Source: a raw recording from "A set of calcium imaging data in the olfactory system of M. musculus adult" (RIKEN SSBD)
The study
Two-photon calcium imaging in living adult mice, from sensory neurons in the nose to olfactory bulb glomeruli and mitral/tufted cells. It compares activity during nasal airflow (natural breathing, artificial sniffing or continuous flow) and during odors at several dilutions.

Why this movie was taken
It is one trial of a concentration series with valeraldehyde and benzaldehyde; the file name suggests that this is the no-odor blank. The mouse is tracheotomized, with artificial sniffing at one cycle per 0.6 s (inferred). The indicator is GCaMP3 (brighter when calcium rises), in mitral/tufted cells, probably their dendrites in glomeruli (inferred). Both panels show the same 509 x 24 µm strip, 0.66 µm per pixel. Top: gray fluorescence, lightly smoothed. Bottom: dF/F against the mean of 48-53 s, blurred: black no change, red +30%, yellow +80%, white +150% or more, blue -25%, cyan -50%. Each of 207 frames averages 3 scans, 0.106 s apart, covering 48.0-69.8 s of a 73 s recording. No stimulus or breathing trace exists; odor onset in the sister trials is inferred at about 55 s. Motion and bleaching are uncorrected.

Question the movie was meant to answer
Without odor, does the calcium signal change over time under artificial sniffing, and if so, where in the strip and with what timing?

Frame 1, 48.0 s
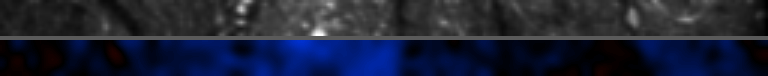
This strip probably crosses several olfactory bulb glomeruli, the neuropil balls where sensory axons carrying one odorant receptor type synapse onto the apical dendrites of mitral and tufted cells. GCaMP3 in those output neurons brightens as calcium enters through synaptic receptors and voltage-gated channels, while periglomerular and other local interneurons restrain them. From other work, many sensory neurons also respond to airflow pressure, so even clean air can drive some glomeruli with each sniff. Here the tracheotomy uncouples nasal airflow from breathing, and this apparent blank asks what that imposed airflow, or the bulb's own activity, does without odor.

At this moment the output dendrites are mostly quiet. The fine-textured neuropil is divided by dark gaps, probably glomerular borders or vessels. One central domain sits about 12% below its own 48–53 s mean and stops abruptly at such a gap; a second domain near one end is more weakly below, by about 6%. Since that mean includes any activity in the next five seconds, these dendrites are probably in a trough between calcium rises rather than actively suppressed, though one frame cannot separate this from slow drift. The brightest structure, perhaps a strongly labelled cell body or dendrite, shows no calcium rise of its own.

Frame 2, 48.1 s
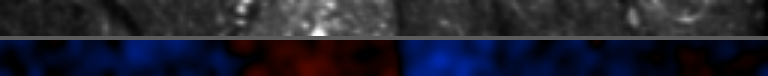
The output dendrites in the central domain have just taken up calcium: within one frame, about 0.1 s, GCaMP3 there climbs from about 12% below its mean to about 4% above it. The rise fills most of the domain and ends at the same dark gap, as expected if mitral and tufted dendrites sharing one glomerulus are excited together by their common sensory input. Its speed and sharp border favour the earlier idea of a trough between calcium rises and argue against slow drift.

Just across the gap, the neighbouring dendrites instead fall further, to about 10% below their mean. They may be in a different phase of their own cycle, or inhibited by local interneurons, but one step cannot decide. The bright spots hold their positions, so sideways tissue movement is an unlikely cause, though a small focus shift remains possible. An airflow-driven sniff response is a plausible source; repetition near every 0.6 s would support it.

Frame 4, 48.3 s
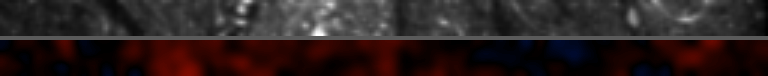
The output dendrites along the strip are being recruited in sequence rather than all at once. The central domain's calcium rises further at 48.2 s, joined by dendrites near the end with the curved bright process, then eases by 48.3 s. Only then do the central domain's two neighbours catch up: across the sharp gap, GCaMP3 climbs from well below its mean to about the mean, and on the opposite side dendrites go clearly above it.

The neighbour's trough therefore looks more like a later phase than lasting inhibition, although local interneurons could be setting the delay. In other work, glomeruli respond to a sniff with different latencies, partly from sensory input and partly from inhibition; lags of 0.1–0.2 s fit that here. A single focus shift would not easily produce this stepwise order with a sharp border. Less than one 0.6 s cycle has passed, so linking it to airflow still requires repetition.

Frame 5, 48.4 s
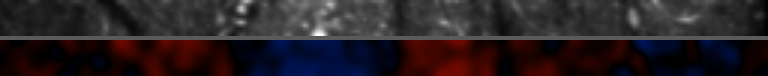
The dendrites that were recruited first are now losing their calcium signal, while those recruited later are reaching their peak. The central domain falls from about 5% above its mean to about 5% below it, and the end with the curved process also drops slightly below. Across the sharp gap, the neighbour climbs from about its mean to roughly 9% above, and the dendrites beyond it also pass their mean. On the central domain's other side, the signal is still raised but easing.

Neighbouring glomeruli thus seem to run out of phase, the central one leading by about 0.2 s. Different input latencies, or inhibition by periglomerular cells, could explain this. The opposite changes argue against a uniform focus shift or bleaching. The fall is brisk for GCaMP3 but not impossibly so: in beating heart cells its signal decayed in about 0.2 s (PMC4630588), though slower in other preparations, so tissue pulsation need not be invoked but is not excluded. If sniffing paces the cycle, the central domain should rise again near 48.7 s.

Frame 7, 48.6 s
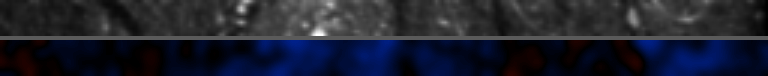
The output dendrites are running down into their troughs in the order they were recruited. The central domain reaches its low, about 13% under its mean, at 48.5 s, with the end holding the curved process close behind. Across the sharp gap, the neighbour is still above its mean then and drops slightly below only at 48.6 s; dendrites on the opposite side also lose their rise. By 48.6 s the central domain is already recovering while the neighbour is still on its way down, so the low levels seen across the strip are a brief overlap of different phases.

Central and end domains are low again about 0.5–0.6 s after their opening trough, as expected if each artificial sniff briefly excites the glomeruli and the dendrites then clear calcium by pumping and buffering. One cycle without an airflow trace cannot establish this. The lag now holds on the way down too, favouring different glomerular timing, though pulsation may contribute.

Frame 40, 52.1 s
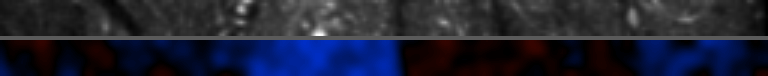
The output dendrites are still cycling after about six periods, with the same rhythm and order of recruitment and no weakening. In the latest cycle the central domain goes from trough at 51.5 s to a peak about 10% above its mean at 51.8 s, then back to roughly 14% below by 52.1 s. The end domain peaks with it. Across the sharp gap, the neighbour is lowest at 51.7–51.8 s and highest at 52.0 s, about 0.2 s later; its own low comes as the central domain rises.

The cycle lasts 0.60 s, which matches the inferred artificial sniff and makes airflow-driven sensory input likely without odor. In other work, mitral and tufted cells also oscillate with respiration in odor-free air (PMC5179112). The repeatable lag suggests that each glomerulus has its own sniff phase, probably set by input latency and local inhibition. Breathing through the tracheotomy could move tissue, but sideways movement at this rhythm is under 0.1 µm and an unresponsive oval body beside the end domain keeps its brightness to about 1%, so motion probably adds little.

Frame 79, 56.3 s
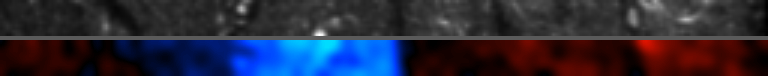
Output dendrites in the central domain have lost their sniff cycle and sit in sustained suppression. After a normal peak at 54.8 s their GCaMP3 runs down past its usual trough, to about 18% below the mean at 55.2 s, and the next rise fails to come. It then sinks to about 33% below by 56.2–56.3 s, locally near 45%. Calcium below the old trough suggests they have lost ongoing excitation as well as their sniff response. Other dendrites gain at the same time. The end domain jumps to about 21% above its mean at 55.4 s and 27% at 56.1 s, against peaks of 7–11% before. Dendrites between it and the neighbour rise to about 11%. Those at the opposite extreme of the strip, previously almost silent, flare by about 15% at 55.4–55.5 s and fade within half a second. The neighbour across the gap keeps cycling at full size, peaking at 55.6 and 56.2 s.

The sniff rhythm has therefore survived, which argues against airflow simply stopping. Focus shift or bleaching fits poorly with suppression ending at the same sharp border and bright spots staying put. Lateral inhibition or reduced sensory input probably silences the central glomerulus while others gain drive; in other work strong lateral inhibition links only a few glomeruli (PMC6367436). The onset coincides with the inferred odor time of the sister trials, which makes a stimulus-free blank doubtful: an odor trace, solvent or valve-related flow change is possible.

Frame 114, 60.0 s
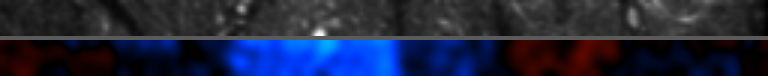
Output dendrites in the central domain are still suppressed more than four seconds after onset, but the hold has eased. Their GCaMP3 stayed near 33% below the mean, almost without rhythm, until about 57.5–58 s; it now moves between about 20% and 29% below. Within that low range a sniff ripple has returned since about 58.4 s, shallowest at 59.6–59.7 s as the end domain peaks. Some excitation probably still arrives with each sniff but is mostly vetoed by interneurons or weakened at the sensory terminals.

The end domain still swings from about its mean to 18–20% above, down from 26% at 56.7 s. Dendrites between it and the neighbour have meanwhile gained a stronger, later sniff response, peaking near 15% at 58.6 and 59.8 s, about 0.1 s after the end domain. The neighbour across the sharp gap kept its early peaks until 58.0 s, but by 59.8 s it barely reaches its mean, so it too is losing drive, several seconds after the central domain did. Such glomerulus-specific changes, each with its own time course, suggest a continuing stimulus or altered airflow, or slow bulb inhibition, rather than bleaching.

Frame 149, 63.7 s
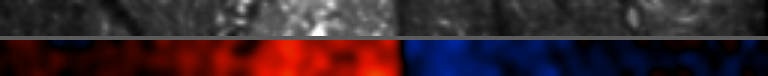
The central domain's output dendrites have escaped suppression abruptly and rebounded past their original state. Their ripple had been growing since 60 s, but at 61.1 s they were still about 25% below the mean; the next sniff upstroke carried them to about 31% above by 61.5 s, and the following one to 42% at 62.0 s. The dendrites on the side away from the sharp gap join in, reaching about 35% about 0.1 s later, although they had been only mildly suppressed. GCaMP3 in the central domain now cycles between about 1–4% above the mean and about 32% at 63.2 s, and climbs again by 63.7 s. Even the troughs exceed the early ones, while the swing itself is only slightly larger than at the start, so the dendrites have mainly gained steady excitation.

The end domain loses its extra drive within about a second, dipping to 11% below at 62.3 s and then cycling slightly below its mean. The neighbour across the gap was lowest from 60 to 62.5 s, before and during the central release, and now peaks again at 63.4 s, late and weakly.

This reversal at about 61.2 s fits the end of an odor or flow change. Release from local inhibition, rebound excitability or recovered sensory-terminal release could explain the overshoot. Bleaching cannot explain it, and the sharp border argues against a focus shift as the main cause.

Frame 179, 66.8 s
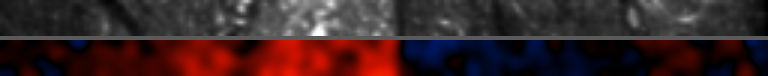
The output dendrites in the central domain are still in rebound, but the steady part of it is fading while the sniff response persists. Their GCaMP3 now peaks about 23–25% above the mean, at 66.2 and 66.8 s, and falls about 5% below it at 66.5 s, where the 63 s troughs stopped just above the mean. The cycle average has sunk from about 20% to about 10% above the mean, with a nearly unchanged swing. Steady excitation is therefore probably draining away, although even this trough is shallower than the early ones of about 13%. A rebound lasting five seconds favours slowly recovering inhibition or sensory-terminal release over a brief intrinsic rebound in each cell.

The end domain again rises with the central one, moving between about 9% below and 4–9% above its mean, which is its original rhythm without the extra drive. The neighbour across the gap still peaks later, near 66.4 s, and weakly. The old order of recruitment has thus outlasted the disturbance, as expected if input latency and local wiring set it.

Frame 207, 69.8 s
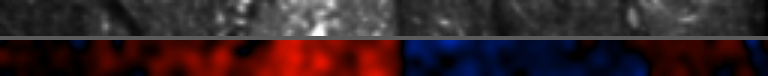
The output dendrites in the central domain keep their sniff response while their rebound baseline runs down further. GCaMP3 there still reaches about 20% above the mean at 69.2 s and 18% by 69.7–69.8 s. It now falls about 10% below at 69.5 s, deeper than the 5% at 66.5 s and nearing the early trough. The cycle average is only about 5% above the mean and the swing is close to its original size, so the peaks remain higher than at the start mostly because the baseline is still slightly raised. Residual disinhibition or restored transmitter release from sensory terminals could sustain that remainder.

The end domain rises with the central one to about 5% above its mean. The neighbour across the sharp gap peaks at 69.4 s, still about 0.2 s later and weaker than early on, although slow fading of a few percent, also seen in the unresponsive oval body, may account for part of that.

This apparent blank thus shows a persistent, glomerulus-specific rhythm of 0.60 s, overlaid by a slow suppression and rebound. An odor trace, solvent or flow change remains a plausible but untested cause of that episode.

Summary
Mitral and tufted dendrites in each glomerulus are driven by sensory axons and restrained by local interneurons; GCaMP3 reports the resulting calcium. From 48 to 55 s the central domain cycled every 0.60 s, between roughly 13% below and 10–17% above its mean (fractional changes are somewhat understated, because the detector offset is not subtracted). The domain at the end with the curved process cycled with it, while the neighbour across the sharp gap peaked about 0.2 s later. From about 55.2 s the central dendrites ran past their usual trough and skipped the next rise, entering suppression, about 33% below the mean at its deepest (56–57.5 s). A ripple returned from about 58.4 s and the suppression eased. The end domain meanwhile peaked up to 27% above its mean, dendrites beside it gained a later sniff response, and the opposite extreme of the strip flared by about 15% at 55.4–55.5 s. At about 61.2 s the central dendrites switched within a few frames to an overshoot, 42% up at 62.0 s, joined by the dendrites on the side away from the gap. The central troughs were back slightly below the mean by about 64 s, but peaks near 20% continued to 69.8 s.

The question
Largely answered for where and when, not for why. Calcium does change over time: a 0.60 s rhythm runs through the recording, nearly vanishing only in the central domain and the dendrites beside it at about 56–58 s. Timing differs by place, with the neighbour lagging by about 0.2 s throughout, and the same lag appears before odor in the sister trials. The suppression (about 55.2–61.2 s) is strongest in the central domain and ends at the sharp gap; the rebound stops there too but spreads to the other side. Sideways movement at the rhythm is under 0.1 µm and an unresponsive oval body stays steady to about 1%, so tissue pulsation is probably a small contributor. The movie cannot show that airflow paces the rhythm, because there is no flow trace. Nor can it show that nothing was delivered: the odor trials change at the same 55.2 s and several step back at 61.3–61.7 s. A valve-related flow change, solvent or odor trace is therefore plausible. The odor trials examined first excite the central domain at that time, so a simple trace of either odor is not the obvious explanation.

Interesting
1. Release from suppression is abrupt, riding one sniff upstroke from 25% below to 31% above the mean, yet the overshoot fades over seconds. Inhibition or presynaptic depression may have spared transmitter or excitability for a rebound. The pattern is clear; the mechanism is a guess. Imaging sensory terminals and dendrites together, then blocking GABA receptors locally, would separate these.

2. Glomeruli change in opposite directions and with their own time courses: the end domain gains calcium from 55.4 s while the central one loses it, and the neighbour's cycle average sinks only from about 59 to 62.5 s. Lateral inhibition could link them, or they may simply receive different input; in other work strong lateral inhibition reaches a glomerulus's output cells from only a few others (PMC6367436). Confidence is good that the opposition is neural, low on linkage. Stimulating one glomerulus optogenetically while imaging the others would test it.

3. The central rhythm fades to almost nothing, returns as a ripple from about 58.4 s, then resumes at the original phase, while the end domain and the neighbour keep that phase throughout. This suggests an external pacemaker whose drive is blocked and gradually readmitted. Confidence is fairly high for the shared clock and moderate for the block. Changing sniff rate independently of breathing, with a calcium-insensitive reference fluorophore, would test it.

